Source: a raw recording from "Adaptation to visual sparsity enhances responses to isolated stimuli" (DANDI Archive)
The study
The authors use two-photon imaging of genetically targeted motion-vision neurons in the optic lobe of living, head-fixed Drosophila viewing light and dark patterns. They ask whether and how ON- (brightening) and OFF- (darkening) pathway neurons adapt to stimulus sparsity, that is, whether contrast changes are rare and isolated or dense. The optic lobe is built of repeating columns; neighbouring columns serve neighbouring points of the visual field.

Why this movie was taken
It is one of many recordings of different cell types and flies, not chosen for what it shows; it may be uneventful. Tm1 neurons (OFF-pathway medulla cells) express GCaMP6f (brighter = more calcium) in a female aged 2-7 days (w+; R41G07AD, UAS-GC6f; R74G01DBD/+). One optical plane; first minute of 15 min; 13 raw frames/s, four averaged per movie frame (about 0.31 s; the file also carries a conflicting rate of 3). Top: fluorescence. Bottom: difference from each pixel's clip median (grey none, white brighter, black dimmer), not from a stimulus-free baseline. Stimuli and their times are not recorded; scale unknown; orientation may be rotated or mirrored. Background subtracted and smoothed; bleaching uncorrected. Speckle is photon noise; paired black and white edges may be motion, faint stripes stray stimulus light.

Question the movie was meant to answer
Does calcium signal in Tm1 neurons change during visual stimulation, and if so where, when and in which direction?

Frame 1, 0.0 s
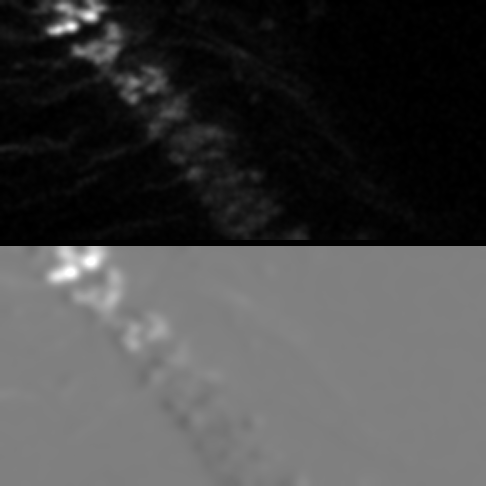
Tm1 neurons form one of the main OFF channels of the fly's visual system. From other work, lamina neurons, chiefly L2, drive them when light dims at their point in space (PMC4496578). They carry that signal from the medulla to the first layer of the lobula, where they excite the dendrites of direction-selective T5 cells, probably through acetylcholine (PMC6338461). There is one Tm1 per column (PMC6797552), so a row of Tm1 arbors is a strip of the retinotopic map. The experiment asks whether their responses to darkening change when contrast events are rare or dense.

Here the arbors line up as a row of knotted clusters, roughly one or a few columns each. Thin neurites join from one side, and on the other side faint, fine processes arc away and converge. A row with fibres on both sides fits arbors given off along the axon in the proximal medulla, with the axons leaving for the lobula through the second optic chiasm, better than terminals in the lobula, though the latter are not excluded.

Calcium is already uneven along the row. The clusters at one end are brightest and well above their own clip median, the next few are moderately raised, and those toward the other end sit at or slightly below it. Fading dye alone should leave the whole row high at the start, so a local difference in activity is likelier, perhaps darkening in one part of the visual field. Tissue displacement could contribute, and without stimulus times the cause stays open.

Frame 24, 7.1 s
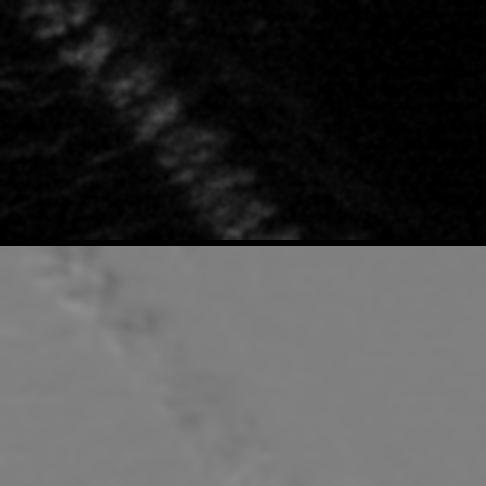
The Tm1 arbors at the active end of the row have let their calcium fall back to the level of their neighbours. The excess in the outermost cluster falls to about half within 0.3-0.6 s and is gone by about 1.2-1.5 s. The next clusters along, only moderately raised at the start, have lost nearly all of theirs within one movie frame, while the far end hardly changes. The faint remainder at 2.5 s is better explained by displaced tissue than by calcium.

A quick, local drop that then levels off fits calcium being pumped out and buffered after a brief excitation, with GCaMP6f releasing its calcium, better than bleaching, which should dim the whole row. The excitation itself began before the clip, so its trigger is unknown: a local darkening, or perhaps the start of scanning or display.

The row then stays at or slightly below its clip median, with only weak local rises: in a narrow mid-row cluster and a band further along at 4.6-5.2 s, and at the very edge of the row at 6.5-6.8 s. The arbors shift toward their neurites around 6.8 s and have mostly come back by 7.1 s, so the faint paired edges then reflect brain movement.

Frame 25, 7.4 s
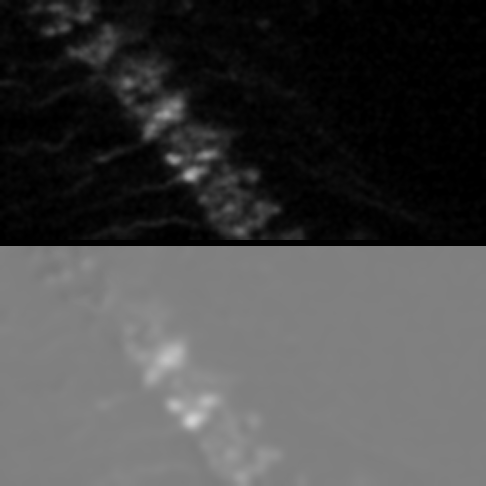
Tm1 arbors across the middle of the row and on toward one end have taken up calcium within about one movie frame, the first strong rise since the opening decay. One narrow, whole cluster brightens, and in the next cluster along three compact spots light up together, roughly tripling their signal while the surrounding arbor rises much less. These spots may be knots of a single Tm1 arbor, with calcium probably entering through voltage-gated channels as the cell depolarises. Clusters beyond them on that side rise more moderately, by about 60-80% of their resting signal, and the two outermost clusters at the opposite end stay near their median.

The arbors have also moved back from the displaced, blurred position of the preceding second, so regained focus may add to the widespread brightening and crisper neurites. It does not easily explain the strong rise, which stands well above the clip median without a matching dark edge and spares one end of the row. In a retinotopic map, that fits darkening over part of this strip of visual space, but with no stimulus record this remains a guess.

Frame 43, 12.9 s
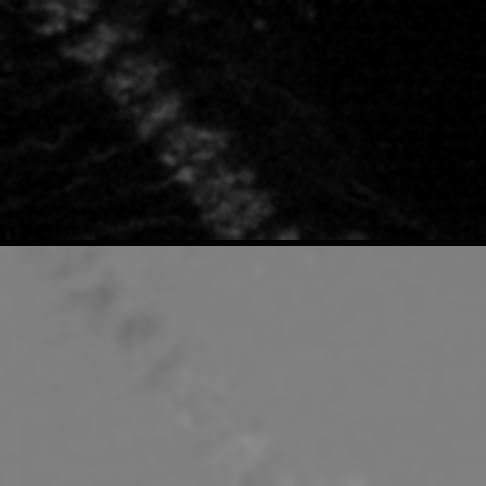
Tm1 arbors finish the mid-row response and then go through brief, local calcium rises at different places, each gone or much reduced about a second later. At 7.7 s the narrow cluster and the three spots have lost half or more of their excess, while the large cluster toward the end of the row still holds its rise and the arbor just beyond it peaks. Excitation therefore reached that end slightly later, as a moving dark edge might produce. The row has cleared by 8.3 s.

At 9.2 s the narrow cluster, along with the neurite entering it, rises again, only weakly. At 10.2 s calcium rises instead in a narrow band across the next cluster, beside the earlier three spots, perhaps one Tm1 arbor. The large end cluster beyond that follows at 10.5-10.8 s and again at 12.0 s, with the band weakly raised in between, and both have mostly faded by 12.9 s.

Tissue displacement would shift neighbouring clusters together, so these separate transients fit column-by-column excitation. The repeats do not keep one order, so unrelated local darkenings are likelier for them than a drifting edge.

Clusters toward the other end stay slightly below their median, which could be low activity or a small focus change rather than inhibition.

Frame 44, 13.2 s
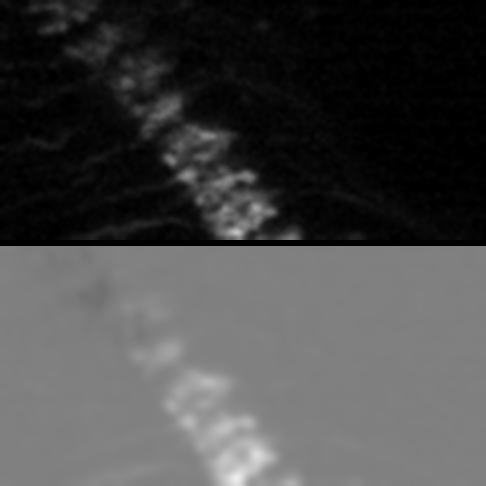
Tm1 terminals across about half the row have taken up calcium together within one movie frame, the broadest rise since the clip began. It is strongest in the large end cluster, where many knots, probably boutons, light up at once. It stays strong through the mid-row clusters and weakens beyond them, while the two at the far end remain at or slightly below their median. The neurite running toward the end cluster brightens too, so calcium probably rises along the axon as well as in its boutons, as spreading depolarisation would produce.

The arbors also shift slightly away from their neurites and look crisper, so better focus may add some signal. It hardly explains so large and graded a rise without matching dark edges.

Unlike the earlier one-cluster transients, this near-simultaneous recruitment suggests a larger region of the visual field darkening at once, or an edge sweeping too fast to resolve here. Without a stimulus record, that remains a guess.

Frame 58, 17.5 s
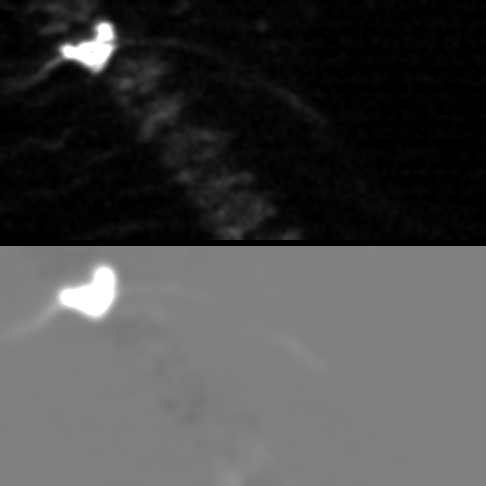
A single Tm1 neuron, probably, has undergone a calcium surge far larger than any earlier response. It begins at 17.2 s and by 17.5 s fills one cluster near the row's other end, which was unremarkable at 16.9 s, while its neighbours stay near their median. Movement cannot explain this. Intense local OFF drive is possible, but the size and isolation also suggest a spontaneous, regenerative or abnormal cell-wide calcium event.

The surge lights the neurite entering the cluster and, on the opposite side, a thin process arcing away. An arbor with a co-active neurite on both sides fits a medulla arbor whose axon continues toward the lobula.

Before this, the broad response had swept to the row's other end within a movie frame: at 13.5 s the outermost clusters rise as the large end cluster, active first, is already falling. That ordered delay, about 0.2-0.4 s across the row, favours a fast edge or successive darkenings over one simultaneous darkening. Most of it had cleared by 14.2 s, and only weak, local rises followed.

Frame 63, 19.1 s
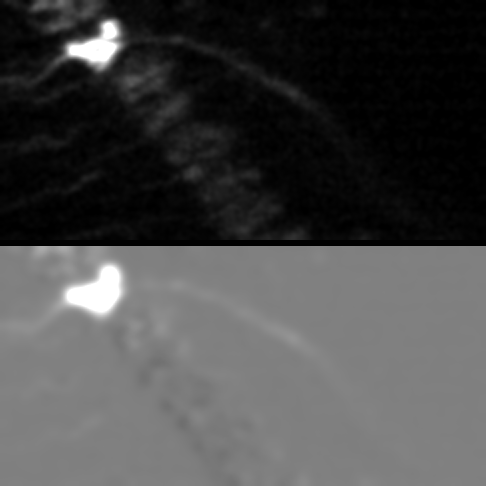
The surging Tm1 neuron holds its arbor calcium very high for at least 1.6 s, whereas earlier responses in the row had largely faded within about a second. The display is saturated there, so a slow decline could be hidden. Sustained entry or overwhelmed clearance is likelier than a brief flash response, which strengthens the case for an unusual, perhaps abnormal event.

Calcium signal meanwhile builds in the process arcing away, which brightens and becomes visible further from the arbor through about 18.5-18.8 s. Depolarisation should travel almost at once, so this lag probably reflects calcium accumulating in the process, though calcium or indicator diffusing from the arbor may add to it. Its sweep along the face of the row fits an axon leaving the proximal medulla toward the lobula.

The adjacent cluster shows only a weak, fluctuating rise, so the surge has not recruited the row. On the surging cell's other side, the outermost cluster climbs to a moderate excess at 19.1 s. The tissue shifts then, but the rise remains when the shift is allowed for, so new activity there is likely.

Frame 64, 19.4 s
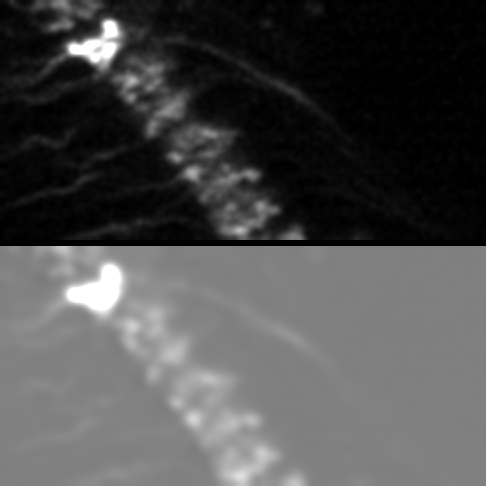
Tm1 neurons along nearly the whole visible row have taken up calcium together within about one movie frame. Apart from the outermost cluster, already moderately raised, the clusters were near or slightly below their median at 19.1 s. Now the knots, probably boutons, stand well above it from beside the surging cell to the far end. Several incoming neurites brighten too. Unlike the graded rise at 13.2 s, this one is fairly even. Because the far end responds as strongly as the surging cell's neighbours, spread from that cell is unlikely. A shared input fits better, perhaps L2 and other lamina neurons reporting widespread darkening or a fast edge starting at the outermost cluster, though no stimulus record confirms it.

The blurred tissue at 19.1 s has come back into focus, which exaggerates the jump, but a rise above the clip median without matching dark edges suggests real calcium entry.

The surging arbor remains very high. Dimmer gaps now separate its knots, which could be sharper focus or the first decline. Its arcing process stays lit, so calcium there has not yet cleared.

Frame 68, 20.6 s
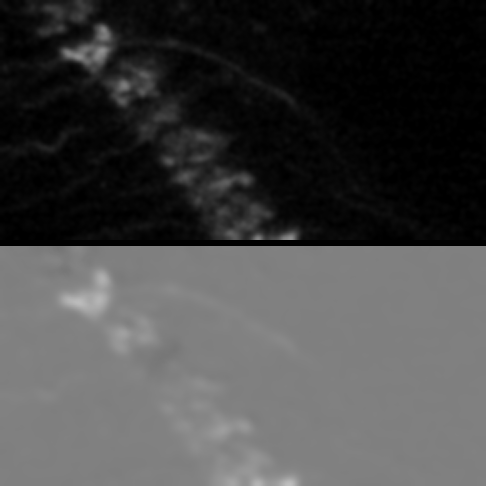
The surging Tm1 neuron is now clearing its calcium. Its arbor falls steadily from display saturation at 19.4 s to moderately above its median at 20.6 s, so the dimmer gaps at 19.4 s were probably the start of this decline. Calcium entry has probably slowed or stopped, letting pumps and buffers catch up and GCaMP6f unbind calcium. This recovery argues against overwhelmed clearance or lasting damage and favours a prolonged but self-ending burst or plateau, cause unknown.

The arcing process fades too, but remains above its median. Its thin line can now be followed almost back to the surging arbor, which supports it being that cell's axon, though a focus shift may help reveal it.

The row's shared response clears unevenly. It is almost gone from the outermost and narrow mid-row clusters by 20.3 s, while the clusters toward the large end cluster stay moderately raised. The arbor just beyond the end cluster peaks last, at 19.7 s, and is still strongly raised at 20.6 s, so that cell is probably driven longer. Rising first at the outermost cluster and last here, the response probably swept along the row, the reverse of 13.2-13.5 s, but only slightly slower than the frame interval can resolve. The surging cell's neighbour brightens slightly at 20.6 s, probably a new weak response.

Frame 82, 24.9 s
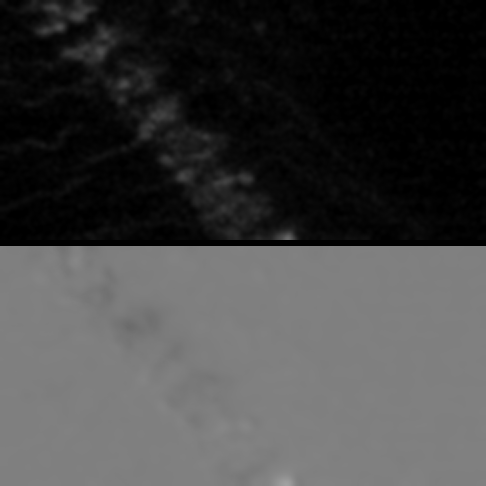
The Tm1 neurons have returned to brief, local responses that jump between columns. The band-like arbor is raised at 21.2 s, its neighbour toward the surging cell at 22.2 s, the large end cluster at 23.4 s, then the band-like arbor and a narrower one at 24.3 s. This order follows no single direction, so separate local darkenings now seem likelier than one drifting edge, though stimulus times are unknown. The neurites entering the end and narrow clusters brighten with their arbors, supporting excitation of individual cells.

The surging neuron has cleared to near its median by 21.2 s, responds strongly at 22.8 s and is nearly back by 23.4 s. It therefore recovered and can still be excited, which argues further against damage. Its arcing process barely brightens this time, fitting the idea that sustained activity was needed to build calcium there.

By 24.9 s most arbors sit at or slightly below their median, probably a lull rather than inhibition, while one spot beyond the end cluster stays raised.

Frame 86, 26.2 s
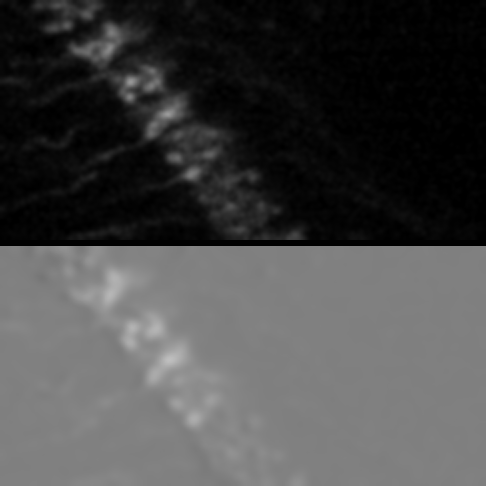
A wave of excitation has crossed the Tm1 row, recruiting one half and then the other about one movie frame apart. The end cluster and its neighbours through the band-like arbor surge at 25.2 s while clusters toward the opposite end are still near or below their median; those clusters then brighten strongly at 25.5 s, as the end cluster is already falling. Neurites follow the same order, each brightening with its own half of the row.

Better focus may exaggerate the rise, but cannot explain this order. Calcium does not clear in the same strict sequence: by 26.2 s both the large end cluster and the outermost one, recruited last, are close to their median, while the middle arbors and the surging cell's cluster remain moderately raised. Length of local drive or speed of removal probably differs between columns.

In a retinotopic map, this fits a dark edge sweeping quickly across the visual field, or two regions darkening in succession; the stimulus is unknown. The spread at 13.2-13.5 s ran the same way.

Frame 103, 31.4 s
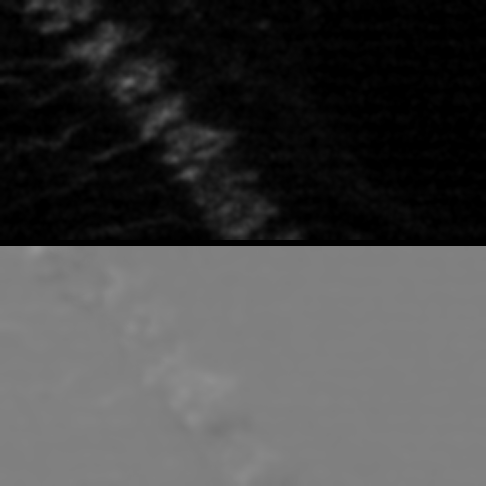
The Tm1 row has cleared the wave's calcium and gone back to sparse, column-specific excitation. By 27.1 s nearly all arbors are close to their median, including those recruited last. The arbor beyond the end cluster responds briefly at 27.7 s. The narrow mid-row arbor then rises, weakly at 28.0 s and more clearly between 28.9 and 29.5 s, with only a smaller rise in the cluster beside it. Its incoming neurite is faintly raised too, which fits excitation of that cell, perhaps by repeated or prolonged local darkening.

At 29.5 s the second cluster from the later-recruited end, the one that surged at 17.5 s, responds strongly. The cluster between it and the narrow arbor stays near its median, so this pair was excited separately rather than by activity spreading along the row. By 30.5 s both have fallen back. The arcing process barely brightens, again suggesting that a brief response builds little calcium there.

The faint, diffuse mid-row rise at 31.4 s is too weak, with slight tissue displacement, to call a new response.

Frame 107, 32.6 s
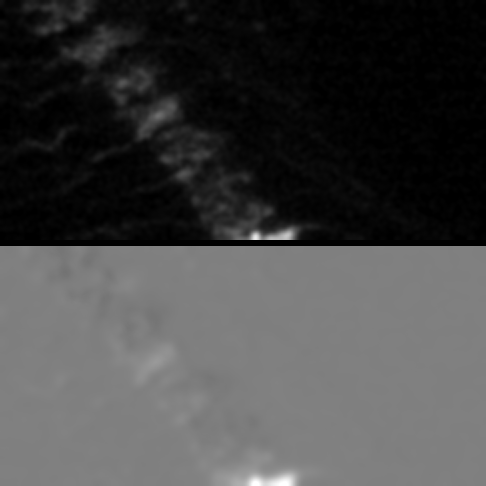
Another wave of excitation has crossed the Tm1 row, this time in the opposite direction to those at 13.2 and 25.2 s. At 31.7 s calcium jumps from the surging cell's cluster through the mid-row arbors, while the band-like arbor and the large end cluster have risen only part of the way. By 32.0 s the surging cell's cluster is nearly back to its median and its neighbours are falling, as the band-like arbor and end cluster peak. The arbor beyond the end cluster peaks last, at 32.3-32.6 s. The outermost cluster at the starting end does not respond, so the drive did not reach the whole row. Sharper focus at 31.7 s may exaggerate the first rise but cannot explain this order.

Reversal along a retinotopic row argues against a fixed delay between columns and fits a dark edge moving the other way, or regions darkening in succession; the stimulus remains unknown.

The arbor beyond the end cluster, only partly in view, stays very bright through 32.6 s while the others clear, so that cell is probably still being driven or is firing a prolonged burst. The narrow mid-row arbor also remains slightly raised.

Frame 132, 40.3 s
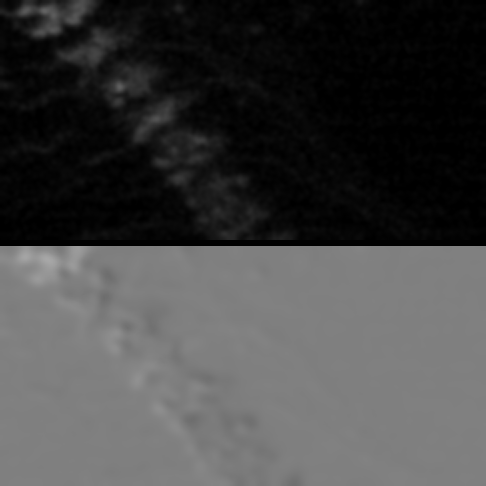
The Tm1 row swings from sparse excitation to another travelling wave and back. By 33.8 s the brightly active cell beyond the end cluster has cleared, so its prolonged drive or burst ended by itself. Calcium is then raised separately in the mid-row cluster and the band-like arbor, and at 34.5 s in the surging cell's cluster and its neighbour. All are near their median by about 35.4 s. A near-lull follows, with small rises mainly in the arbor beyond the end cluster.

At 37.5 s calcium rises first in the large end cluster. At 37.8 s the excitation has spread through the mid-row to the surging cell's cluster, and incoming neurites light up with their arbors. The outermost cluster, still at its median then, rises moderately at 38.2-38.5 s, when the end cluster has lost most of its excess. The wave therefore ran toward the outermost cluster, as at 13.2 and 25.2 s, reversing the one at 31.7 s. This fits a dark edge crossing the strip in alternating directions, or successive darkenings; the stimulus is unknown.

Most of that calcium has cleared by 39.1 s, when the arbor beyond the end cluster responds strongly and the end cluster moderately. At 40.3 s the outermost cluster brightens, probably a local response, though the tissue has shifted toward the neurites and may exaggerate it.

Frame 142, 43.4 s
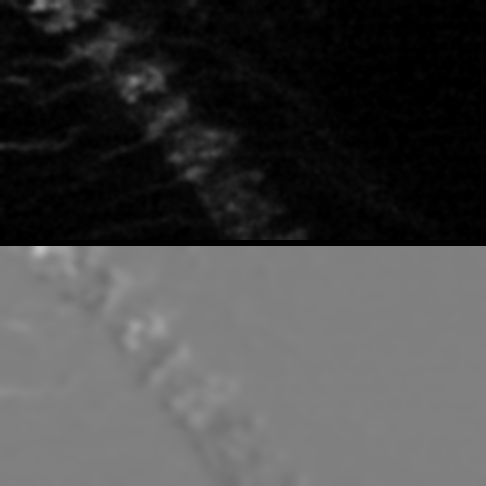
The Tm1 row is back to excitation in separate columns. As the outermost cluster loses its excess by 40.9 s, its neighbour, the cluster that surged at 17.5 s, shows only small, unsteady rises through about 41.8 s, some of which tissue movement may add.

Calcium then rises in the mid-row cluster beside the large end cluster, weakly at 41.2 s and strongly at 41.8 and again at 42.5 s, with a partial fall between. It is confined to a few compact knots on the side facing the end cluster, and a thin neurite joins one of them. The knots rise and fall together, and they are the same ones that lit up at 7.4 s, while the rest of that cluster stays dim. They therefore probably belong to one Tm1 cell, and the cluster holds more than one column. Two peaks about 0.6 s apart, clearing by 43.4 s, suggest repeated local darkening, though no stimulus record confirms it.

From 43.1 s the cluster between the surging and narrow arbors brightens, probably a new response; tissue displacement makes the weaker rises around it uncertain.

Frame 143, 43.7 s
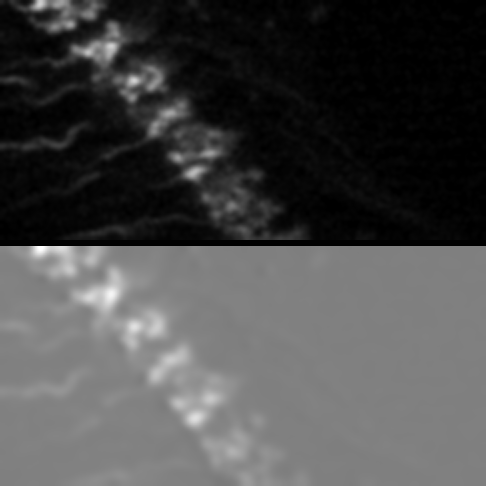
Tm1 neurons along nearly the whole visible row have taken up calcium within about one movie frame. The rise is large in the outermost cluster, the cluster that surged at 17.5 s and its neighbour, and in the mid-row knots facing the end cluster. It continues through the narrow arbor, is only partial in the large end cluster, and is smallest in the band-like arbor and the arbor beyond the end cluster. Neurites brighten along much of the row, so calcium probably rises throughout these cells, not only in their arbors.

The tissue has come back into focus, which exaggerates the jump and sharpens the neurites, but strong excess without matching dark edges supports real calcium entry. A shared OFF input fits best, probably lamina neurons reporting broad darkening. The gradient resembles that at 31.7 s, so an edge starting at the outermost cluster and heading for the end cluster is possible, but one frame cannot show it.

In the mid-row cluster, the knots facing the end cluster again outshine the rest, supporting the idea that separate cells share it. The arcing process stays faint, as in earlier brief responses.

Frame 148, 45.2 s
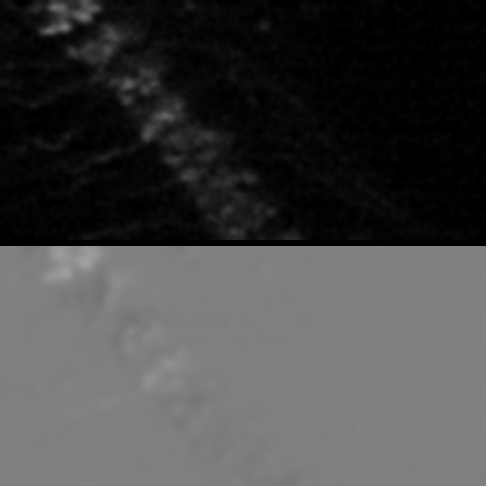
The Tm1 row's broad response turns out to be another travelling wave, running toward the large end cluster as at 31.7-32.0 s. Calcium was already falling in the outermost and surging-cell clusters at 44.0 s, just as the large end cluster and the arbor beyond it reached their peak. In the mid-row cluster beside them, signal evened out at 44.0 s as the knots facing the end cluster dimmed, which again suggests that cells with different timing share it. The recruitment I described as nearly simultaneous at 43.7 s was therefore staggered, fitting an edge sweeping toward the end cluster or successive darkenings; the stimulus is unknown.

Most of the excess had gone by 44.3 s and the row was near its median by 44.9 s, the usual quick clearance after brief drive.

At 45.2 s the outermost cluster rises again, probably a local response, and the narrow arbor is faintly raised. Paired edges in the surging cell's cluster show slight tissue movement, so the weaker rise is uncertain.

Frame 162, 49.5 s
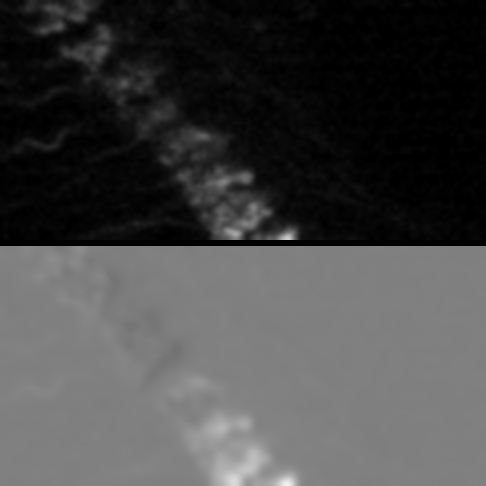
Individual Tm1 columns are excited in turn, and then calcium rises together at one end of the row. At 45.8 s the cluster between the surging cell's cluster and the narrow arbor responds strongly, while the narrow arbor, already up at 45.5 s, is raised more moderately. Each brightens with its incoming neurite, supporting activity of separate cells. The first stays raised through 47.4 s, whereas the narrow arbor nearly clears by 46.5-46.8 s and rises again from 47.1 to 48.3 s. Neighbours with such different timing are probably driven by separate local inputs, with repeated or prolonged darkening of the first column possible. The arbor beyond the end cluster also responds strongly at 46.2 s, far from either of them.

The outermost cluster surges at 48.0-48.3 s, with a weaker rise beside it, and the mid-row knots facing the end cluster follow at 48.3 s. Most of this calcium clears by about 49.2 s.

At 49.5 s the large end cluster, the arbor beyond it and the band-like arbor rise strongly, while the other half stays near its median. Tissue displacement toward the neurites cannot explain this one-sided rise. It resembles the start of the 25.2 s wave, but whether it will travel is not yet visible.

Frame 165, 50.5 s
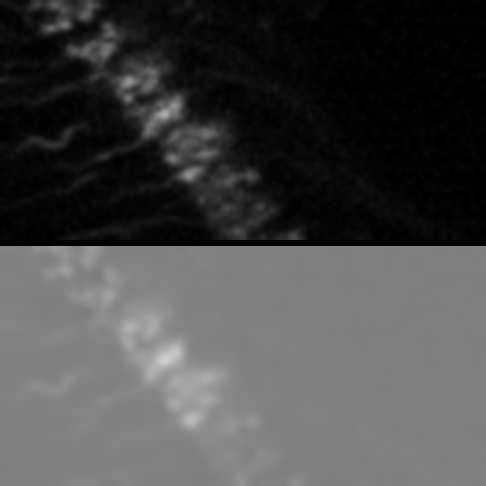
The Tm1 excitation that began at the large end cluster did travel, crossing to the outermost cluster in roughly two movie frames. At 49.8 s calcium jumps through the mid-row and narrow arbors up to the surging cell's cluster. That cluster and the outermost one peak around 50.2 s, while the large end cluster is already falling. This is the direction of the 25.2 s wave, again fitting a dark edge crossing this strip of visual space, or successive darkenings. Refocusing after 49.5 s exaggerates the jump but not the later peak at the far end.

The mid-row knots facing the end cluster respond most strongly. One, with its own neurite, was dim at 49.5 s beside an already active band-like arbor, further evidence that separate cells meet there.

Clearance does not simply follow recruitment: by 50.5 s the late-recruited outermost and surging-cell clusters have lost much of their excess, while the narrow arbor and its neighbours stay moderately raised. Longer local drive or slower calcium removal could explain this.

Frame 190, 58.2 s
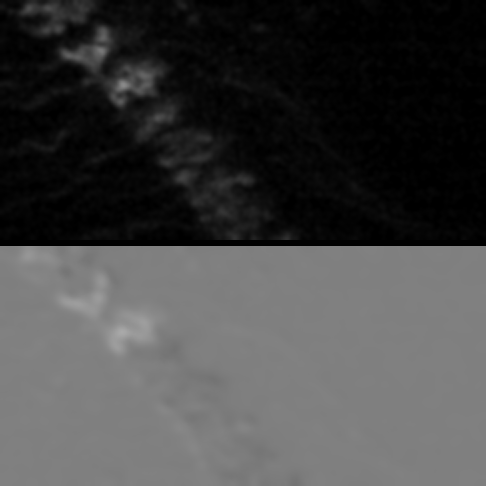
The Tm1 row clears the wave's calcium, returns to sparse excitation, and is then swept once more at 56.0-56.3 s. The large end cluster and the arbor beyond it rise again at 51.4 s, fading by 52.0 s. The band-like arbor beside them is active at 52.9-53.2 s without the end cluster's knots matching it, so they are probably separate cells. The outermost and surging-cell clusters also rise at 52.9 s. By 54.2 s the surging cell's cluster has faded while the outermost stays raised, and the cluster on the narrow arbor's side is now active. Distant columns active in no consistent order fit scattered local darkenings.

The new wave runs toward the large end cluster, the reverse of the one at 49.5 s. The cluster on the narrow arbor's side and the mid-row knots start at 55.4-55.7 s and the narrow arbor follows at 56.0 s. At 56.3 s the band-like arbor and end cluster rise strongly as that first cluster is already falling. The arbor beyond the end cluster peaks last, at 56.9 s, and is back down by 57.8 s. The outermost cluster does not respond. This fits a dark edge moving along the strip, perhaps with a local darkening just ahead of it, or successive darkenings; no stimulus record can confirm it.

At 58.2 s the surging cell's cluster and its neighbour toward the narrow arbor are raised together while the rest of the row stays near its median, so excitation is local again.

